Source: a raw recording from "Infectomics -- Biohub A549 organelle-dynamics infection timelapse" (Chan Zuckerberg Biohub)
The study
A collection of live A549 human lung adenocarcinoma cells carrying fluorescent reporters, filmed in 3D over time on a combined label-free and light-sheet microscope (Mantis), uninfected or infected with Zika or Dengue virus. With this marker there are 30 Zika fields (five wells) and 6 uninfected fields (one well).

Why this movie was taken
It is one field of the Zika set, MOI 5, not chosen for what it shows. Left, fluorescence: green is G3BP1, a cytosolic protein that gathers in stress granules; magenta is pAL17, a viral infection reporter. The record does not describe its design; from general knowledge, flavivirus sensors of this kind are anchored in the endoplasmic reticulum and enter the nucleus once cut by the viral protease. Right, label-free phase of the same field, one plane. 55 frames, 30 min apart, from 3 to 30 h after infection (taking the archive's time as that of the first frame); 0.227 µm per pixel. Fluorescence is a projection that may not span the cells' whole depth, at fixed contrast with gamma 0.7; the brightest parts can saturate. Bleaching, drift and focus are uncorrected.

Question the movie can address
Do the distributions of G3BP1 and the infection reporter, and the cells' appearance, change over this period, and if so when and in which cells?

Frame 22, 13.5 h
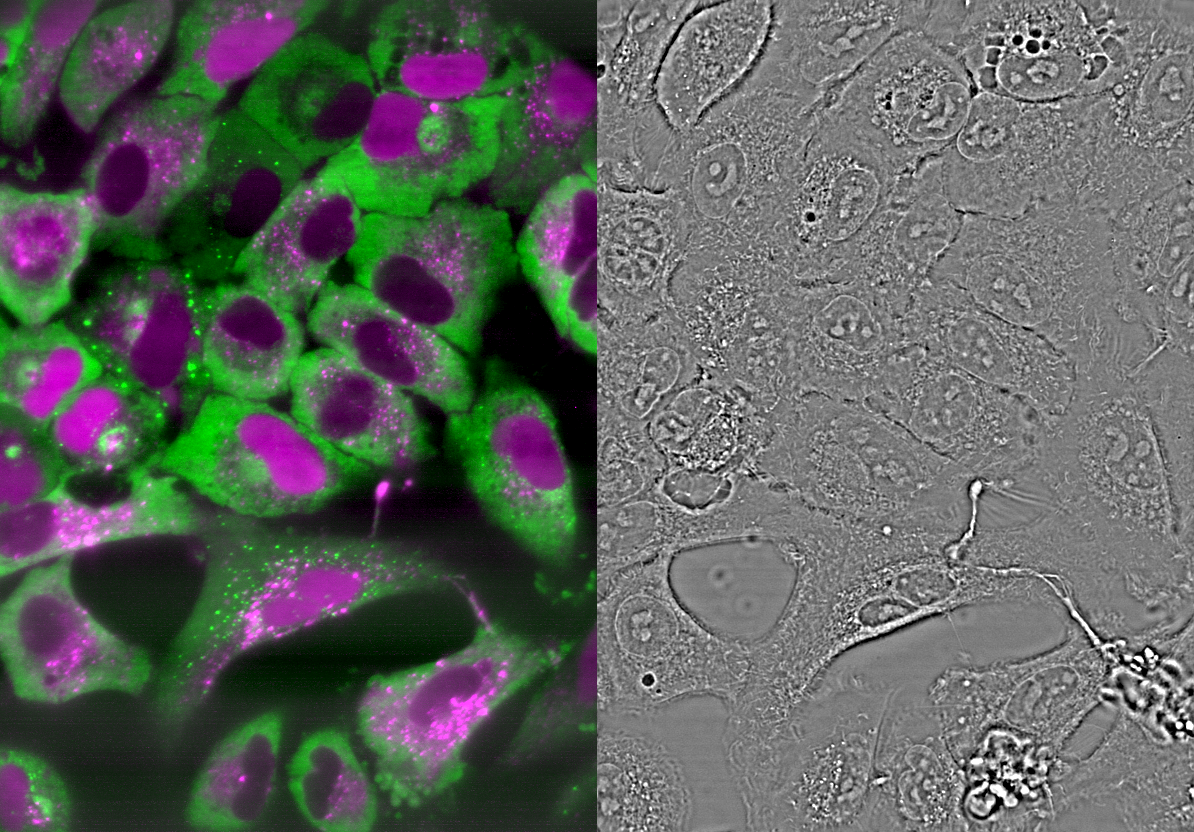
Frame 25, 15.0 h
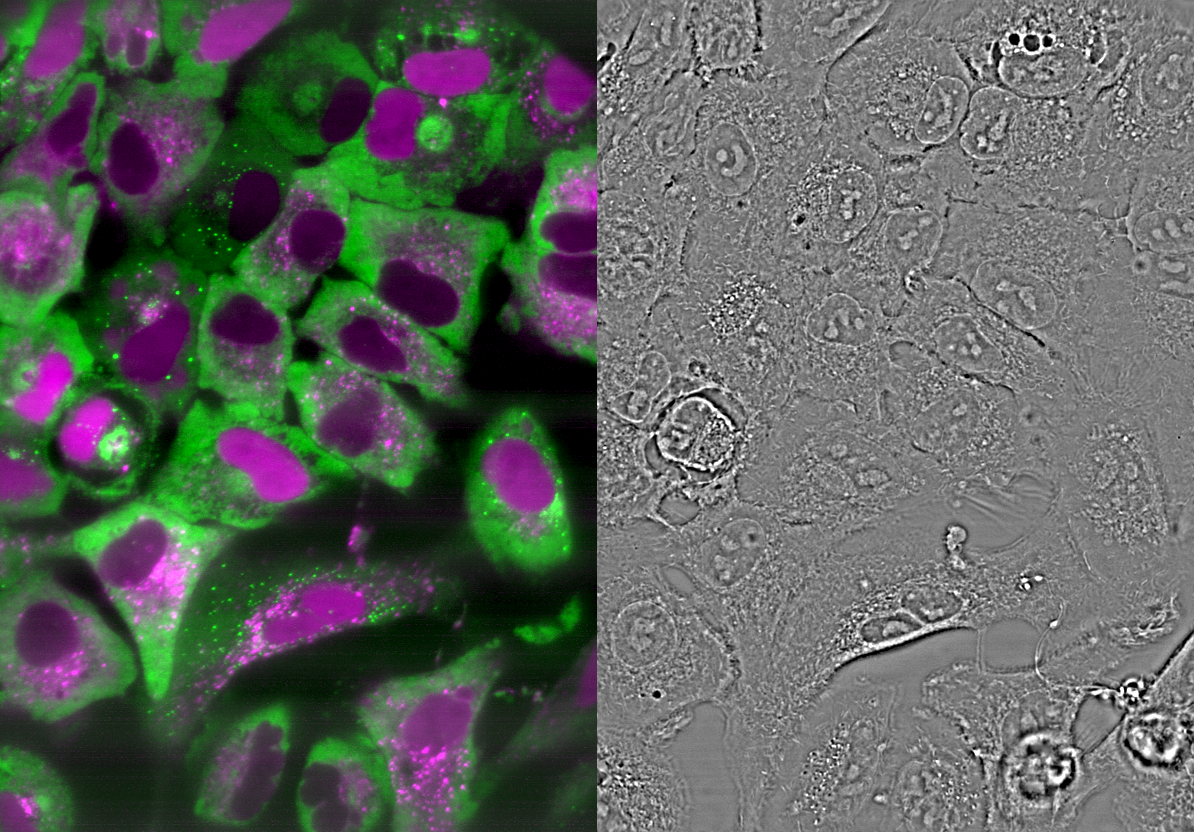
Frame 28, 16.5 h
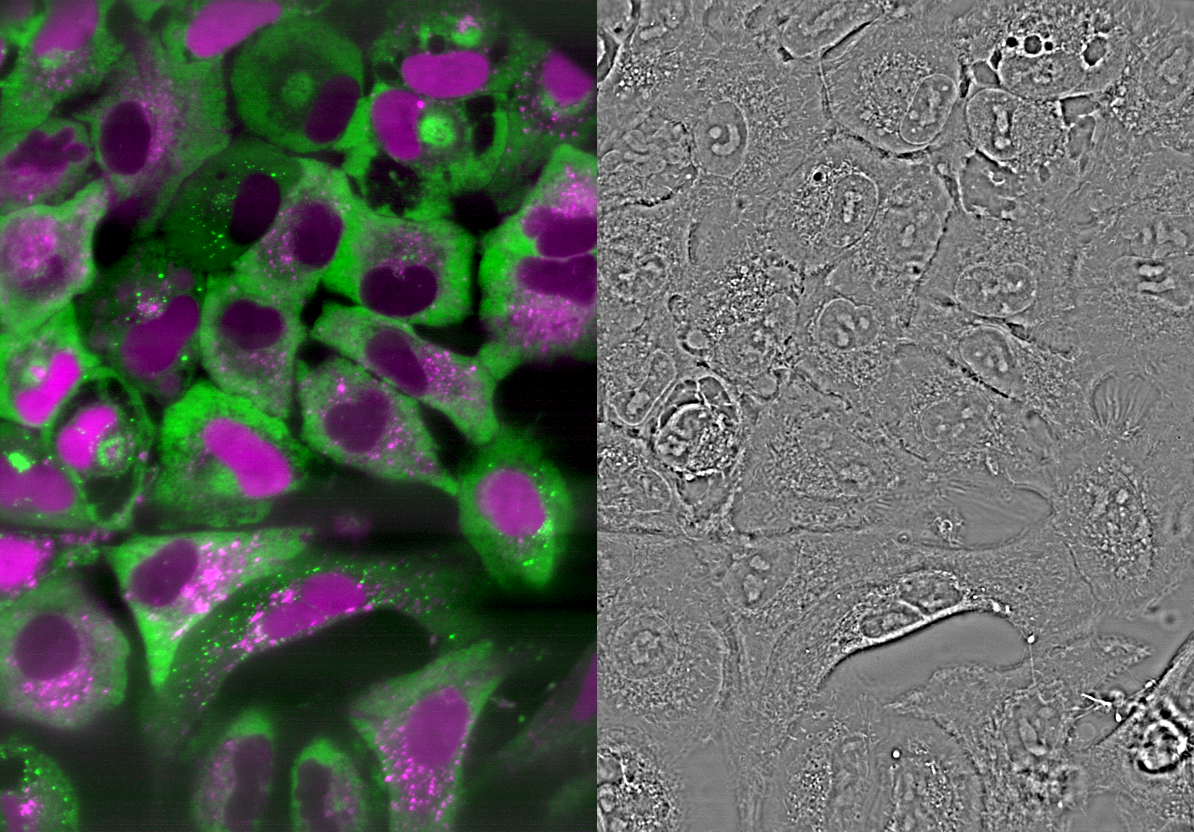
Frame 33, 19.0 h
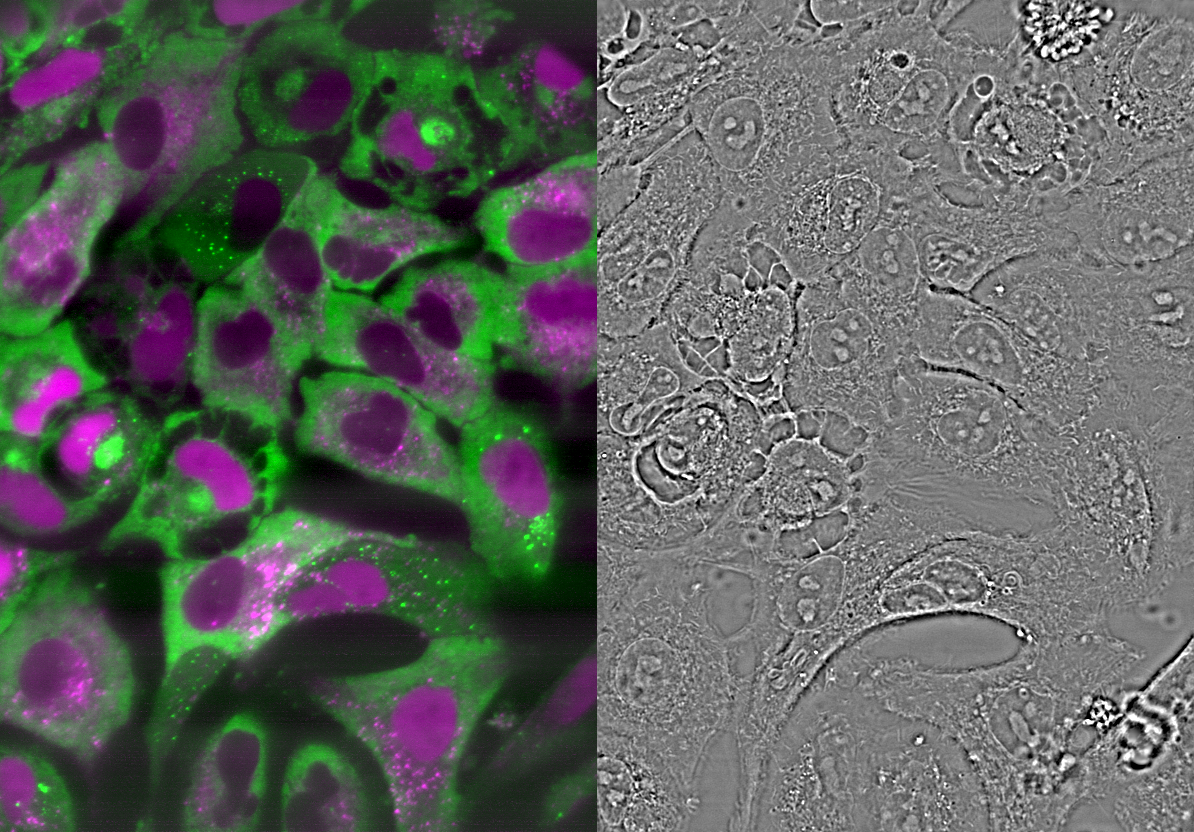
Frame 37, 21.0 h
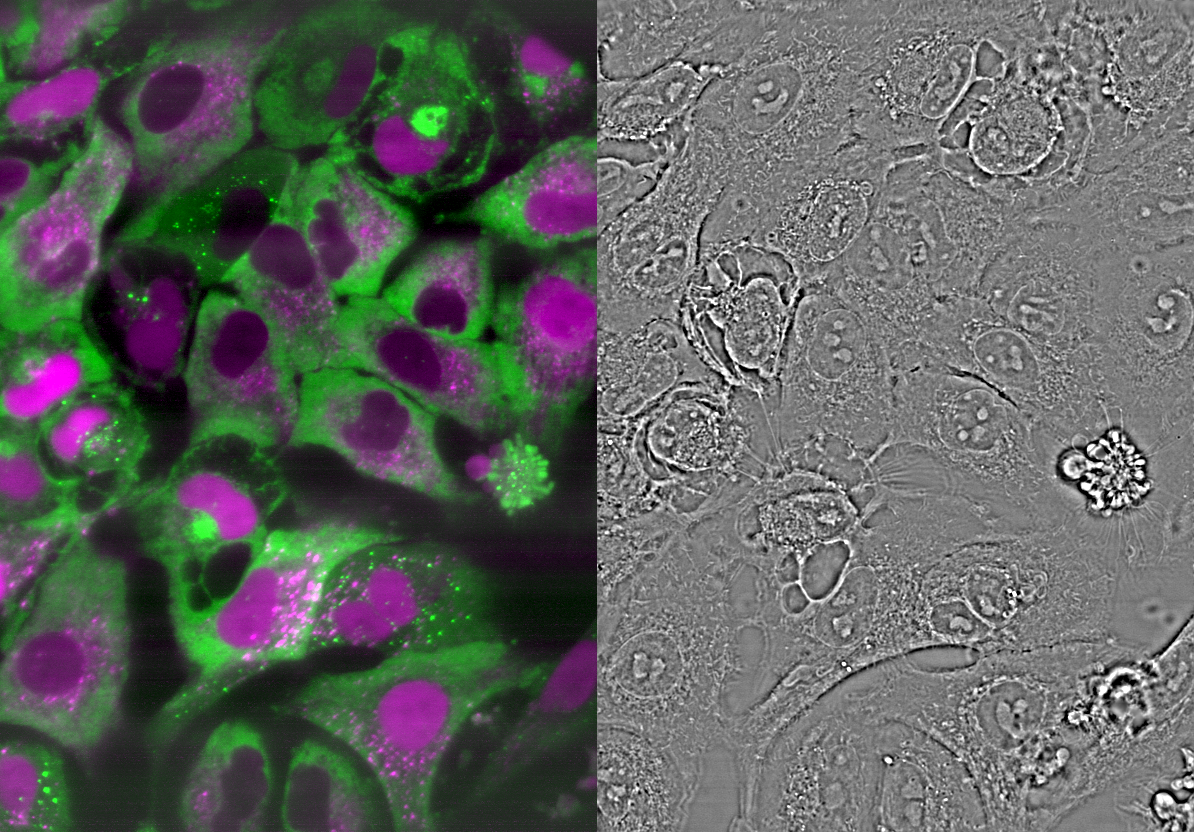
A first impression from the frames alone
A cell with very little reporter also seems to form a perinuclear body and then vacuolate. This cell holds almost no pAL17 from 3 h, yet from about 13-16 h a round, roughly nucleus-sized zone containing G3BP1 lies against its nucleus, which is displaced, and the cytoplasm becomes foamy from about 22.5 h and stays so without obvious death. Its nucleus, black at first, later looks faintly pAL17-positive. If this is the same sequence as in the filled cells, the patch and vacuoles do not need high levels of an ER-anchored reporter, which argues against a reporter overexpression artefact. The earlier notes discuss reporter-poor cells mainly as impossible to judge.

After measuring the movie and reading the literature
Zika-type cell changes without a bright reporter
After Zika virus was added, one lung cell with very little infection reporter switched that reporter on faintly, built a round patch beside its nucleus and filled with vacuoles, so in this one cell the changes did not need a large dose of reporter.

The tests that would settle this cannot be run here: no viral or ER stain, no 3D stack, and no cells without pAL17 or tagged G3BP1. What follows concerns one cell.

At 3 h its net reporter is about a tenth of the field's typical level. With contrast raised, its nucleus is darker than the surround until about 9 h, crosses over at 10-11 h and by 20-25 h reads twice its surround. Haze rises as well, and late nuclear green is not zero, but the difference changes sign while nuclear green is near zero. Control readings are mostly flat or negative; two are slightly positive, one from a badly placed point. The simplest inference is infection with cleavage of a small reporter pool.

At 12-12.5 h a disc of G3BP1 appears beside the nucleus. It is two to three times brighter than its organelle-rich halo but only slightly brighter than the outer cytosol, and mostly about 5 um across, smaller than the nucleus. In phase it has no envelope or nucleoli, and it stays with this nucleus. Projection alone could overlay a neighbour, but the single-plane phase shows a matching disc. Vacuoles spread from 21-22.5 h, and the cell remains attached to 30 h. The nucleus was already off-centre at 3 h, so displacement by the disc is not shown.

The counts limit the claim. Of four low-reporter cells that looked activated, two made a patch and one, this cell, also vacuolated. Its lower neighbour made granules and a small patch, then died; cells in D5 and B5 made granules without a clear disc or vacuoles. Filled cells in other Zika wells do show patches and vacuoles. None was seen in the inspected frames of two overlapping uninfected fields, effectively one.

So a high dose of pAL17 was not needed in this cell. That does not clear the G3BP1 tag, nor give a rule for reporter-poor cells. The biology is largely known: PMC13288479 shows, without this reporter, Zika vesicles gathering on one side of the A549 nucleus; others show live ER convergence, G3BP1 with viral double-stranded RNA and ER-derived vacuoles. What remains new is the order of events in one living low-reporter cell. No paper accompanies the dataset. Deciding work: dsRNA or NS3 staining in cells lacking both tags, with patch and vacuole rates counted against reporter level.

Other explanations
1. Second nucleus or simple vacuole: against, no envelope or nucleoli in phase, and G3BP1-positive; about 2%. 2. Overlapping neighbour or projection of another layer: against, the disc stays with this nucleus from 12.5 to 30 h and the single-plane phase shows a matching disc; about 3%; no 3D stack to close it. 3. Ordinary cell centre or Golgi zone: a granular, G3BP1-poor zone already lies there at 3 h, and the disc may be this zone remodelled; no bright disc was seen in D6 or the B6 poor cell; about 8%. 4. Aggresome rather than replication site: PMC13288479 describes the A549 compartment as both; the movie cannot separate them. 5. Nuclear rise is haze or bleed-through: about 5%. Against, the sign change and near-zero nuclear green at 11-18 h. For, surround and late nuclear green rise, and two control readings were slightly positive: B6 98 vs 95, D6 lobed 90 vs 68, the latter point lying partly on cytoplasm (nuclear green 208). 6. Low-dose reporter toxicity or a G3BP1-tag effect: not excluded; about 5%, given uninfected bright cells without discs.

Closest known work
NEAREST, opened: PMC13288479 (passages read). Zika and West Nile in A549, antibody-stained, no pAL17; replication vesicles cluster on one side of the nucleus at the microtubule-organising centre, aggresome-like, within a vimentin cage, between about 16 and 30 h. Same: virus, cell type, place, approximate timing. Differs: fixed cells; the G3BP1 image read is stress granules in West Nile; no reporter-dose question. It already shows that the compartment does not need this reporter.
PMC10754076 (passages read): live imaging of Zika ER clusters converging into perinuclear compartments of 50-300 um2; no G3BP1. Our disc, about 23 um2 at 5.4 um diameter, is below that range.
PMC6613768 (passages read): G3BP1 colocalises with dsRNA in Zika-infected Huh7 cells and is isolated with replication complexes; fixed.
PMC6971992 (passages read): review citing Monel et al. 2017 (not opened) for ER-derived vacuoles and paraptosis-like death.
PMC9640912 and PMC12336820 (abstracts only): protease-activated flavivirus reporters.
LEFT AS NEW: one live cell in which low reporter, nuclear rise, G3BP1 disc and vacuoles are seen in order. None of the passages read compares these across reporter levels.

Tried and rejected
Automatic tracking wandered inside the objects; early 'body' values in a check use a placeholder position and some late marks are approximate, so key frames were re-measured with hand-placed points. Disc diameter is noisy (4.1-8.2 um) and late values depend on vacuoles in the halo. Two control nucleus points were unreliable (D6 lobed, green 109 and 208). The survey for reporter-poor cells was by eye on selected frames. Patch rate against reporter level was not computed: 4 activated low-reporter cells are too few. Searches did not return the Monel vacuolation paper.

